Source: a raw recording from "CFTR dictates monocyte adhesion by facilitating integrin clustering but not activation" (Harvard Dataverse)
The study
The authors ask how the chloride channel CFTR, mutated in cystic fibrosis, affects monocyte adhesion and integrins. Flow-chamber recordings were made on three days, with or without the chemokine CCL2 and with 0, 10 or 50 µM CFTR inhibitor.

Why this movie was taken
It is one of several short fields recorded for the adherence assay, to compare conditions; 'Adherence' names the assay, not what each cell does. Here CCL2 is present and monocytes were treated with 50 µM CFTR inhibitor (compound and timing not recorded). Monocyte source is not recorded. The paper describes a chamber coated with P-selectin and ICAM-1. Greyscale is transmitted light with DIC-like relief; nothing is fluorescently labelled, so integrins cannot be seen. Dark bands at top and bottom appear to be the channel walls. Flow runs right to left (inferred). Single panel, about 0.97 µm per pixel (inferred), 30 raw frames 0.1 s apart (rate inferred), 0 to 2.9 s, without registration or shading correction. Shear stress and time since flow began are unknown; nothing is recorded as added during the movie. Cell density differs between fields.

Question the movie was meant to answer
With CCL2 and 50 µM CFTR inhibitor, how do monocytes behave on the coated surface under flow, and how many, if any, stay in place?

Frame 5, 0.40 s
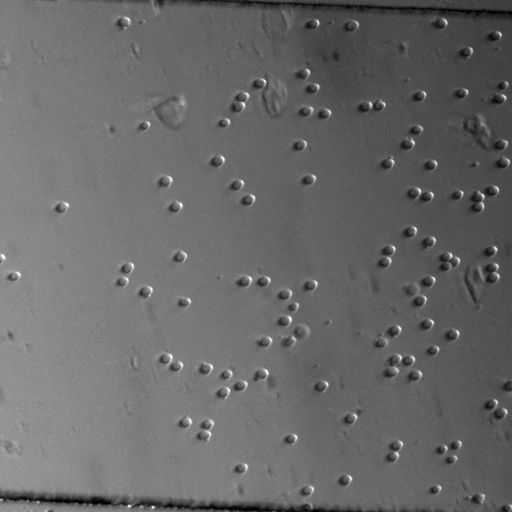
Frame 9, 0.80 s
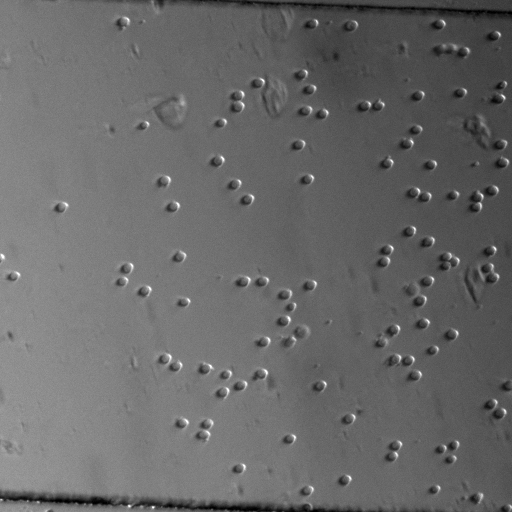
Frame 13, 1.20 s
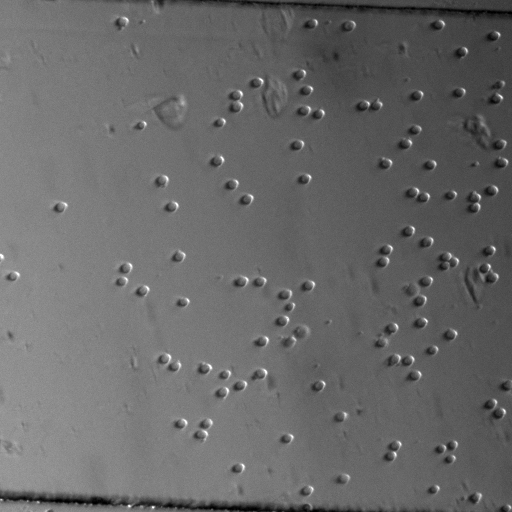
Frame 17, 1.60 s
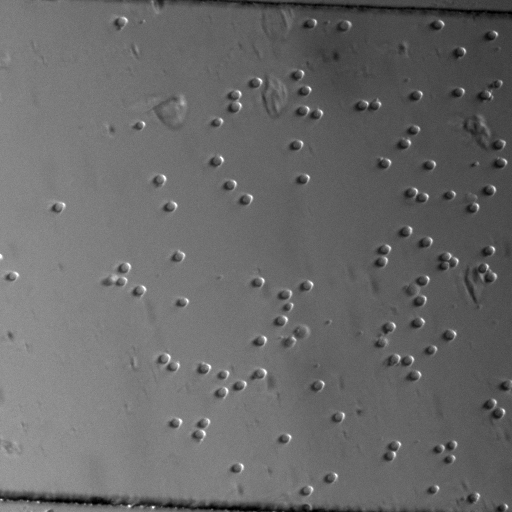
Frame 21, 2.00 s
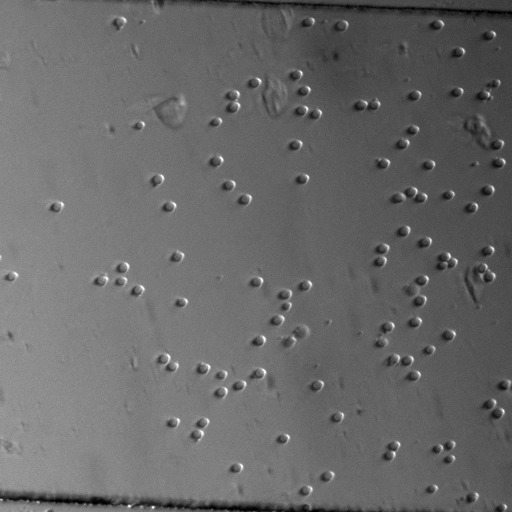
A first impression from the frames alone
A surface bump appears to turn with a rolling monocyte. The notes infer rolling from slow displacement alone, which cannot be told from sliding. In the close-up, this cell carries a small bump that lies on its upstream-upper side at 0.1 to 0.6 s, near the top of its outline around 0.8 to 1.0 s, and on its downstream side by about 2.0 to 2.9 s. The cell advances very roughly 10 µm meanwhile. For a cell about 12 µm across, rolling without slip over 10 µm means roughly a quarter turn, close to the bump's apparent travel. If real, this is direct label-free evidence that it rolls rather than slides, and it supports selectin-like bond turnover under this cell. The bump could instead be a bleb, a microvillus cluster or an attached particle moving over the cell.

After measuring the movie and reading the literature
A bump swings around one monocyte, unevenly
On one slowly moving monocyte a small bump really does swing from the upstream to the downstream side, but in an uneven burst that does not match a ball rolling without slipping, and it could not be shown that the cell body turned with the bump.

What could not be shown comes first. No test proved that the cell body turned with the bump: the rest of the cell image matches best with 0-10° of rotation across the burst and only weakly at +50°. Static DIC shading biases that test toward zero and it had no positive control, so it weakens the rolling reading without settling it. Bond turnover is untestable here. No condition comparison is possible.

Leukocytes caught on P-selectin are expected to roll, but displacement alone cannot tell rolling from sliding. The first reader proposed a bump on one newly captured monocyte as a label-free rotation mark. That bump is real: it is visible in all 29 frames from 2 to 30 and swings from the upstream-upper to the downstream rim while the cell advances 10.4 px, about 10 µm. Marks on stationary cells change angle by 0-2°. It is not a fixed particle, since it travels about twice as far as the cell.

The inference holds only in part. A cell rolling along the flow should carry a mark at constant cross-flow offset. Here the offset varies by 3.56 px; synthetic bumps on a straight path, added to real cells, gave at most 3.0 px in 27 locked runs. The margin is small, and only the ideal axis is firmly rejected, not tilts near it. The stronger point is timing: the bump moves downstream relative to the cell by 0.99, then 3.3, then 0.26 px per px of advance. The middle value exceeds what a rigid no-slip sphere of this size allows (inference) and its 3.0-fold speed-up exceeds the 2.0-fold seen in injected bumps. The net 113° fits distance over radius only at the end points.

Two readings remain about equally likely: a cell turning about a tilted axis with uneven slip, or a flexible or attached bump swept round by flow. A second cell behaves similarly, still for 4.1 px and then moving 1.6 px per px. A third moves steadily at 0.48. A bottom bump lags, other strong automatic marks change little or go the other way, and downstream turning was measured in none of five other movies, two of which were only viewed.

Label-free rotation tracking on P-selectin is published (PMC5349612), as is pivoting on off-centre tethers (PMC4928115). The record does not mention rotation; the source paper could not be opened. What is left is a confirmed, uneven bump swing on one monocyte: a hint of turning, not direct evidence of rolling.

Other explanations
1. The bump itself moves (bleb, flexible microvillus or tether, attached particle swept by flow): about 45%, not separable from the leading reading. For: it outruns no-slip rolling in the burst; body image best matches 0-10°; the centre shifts <0.6 px in y during the burst, so no off-centre pivot is evident. Against: constant radius, stable appearance, proportional motion in frames 2-9.
2. Textbook no-slip rolling: about 5%. For: net angle. Against: 3.3 px per px burst; constant-offset geometry misfits by 1.20 px.
3. Fixed surface particle: <2%. The bump travels about 21 px in the lab, about twice the cell; a truly fixed mark was recognised.
4. Projection, DIC shading, template subtraction or drift: about 3% for the swing as a whole, which is also seen in unsubtracted frames. These can distort detail: injected bumps show up to 3.0 px of false cross-flow range and 2.0x false speed-up, and 3 of 30 runs lost lock, so the exact axis is not secure. With the bright pole alone an 80° axis fits no worse than others (0.56 against 0.51 px); only the ideal 90° axis is rejected (1.18).

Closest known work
Nearest: PMC5349612 (opened at passages). Li, Ha and Chemla track rotation of HL-60 cells rolling on P-selectin, label-free in dark field from internal spots, and separate rotation from translation. Same: rotation set against advance on P-selectin, without label. Differs: HL-60, many marks, whole cycles; they describe v >> rω at detachment, here one external mark briefly outruns the cell.
PMC4928115 (opened at passages): neutrophils on P-selectin; cells pivot when an off-centre tether becomes load-bearing, and slings rotate with the cell. Differs: neutrophils, fluorescent membrane, side view, up to 10 dyn/cm².
PMC8230032 and PMC4474963 (abstracts only): tether mechanics; simulated neutrophils with pseudopods.
Left as new: only an uneven bump swing on one monocyte (weakly a second), cause unknown.

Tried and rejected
Rolling with free radius (0.97 px rms), no-slip R=6 (1.23), spin linear in advance (1.09) or time (1.02) all fit poorly. Increment correlation of angle with advance is weak (0.27; lag 3: 0.14).
Against generality: of 8 isolated main-movie cells with a strong automatic mark and >3 px advance, 2 turn by more than +20° (cells 26, 45), 4 change ≤13° (0, 3, 75, 82) and 2 change -36° and -69° (77, 30); in NA field 6 several strong marks change ≤7° over >10 px. Many of these may be template mismatch or neighbours, not surface marks. A bottom bump lags (cell 0, slope -0.24±0.03).
First injection test lost lock in about 3 of 8 cells because each frame was fitted independently; redone with continuity. The real bump refitted that way differs by up to 1.58 px in a frame, with the same 3.56 px range. Automatic tracks of NA field 6 cell 6 and 50 µM field 4 cell 96 appeared to lock on wrong features and were discarded.

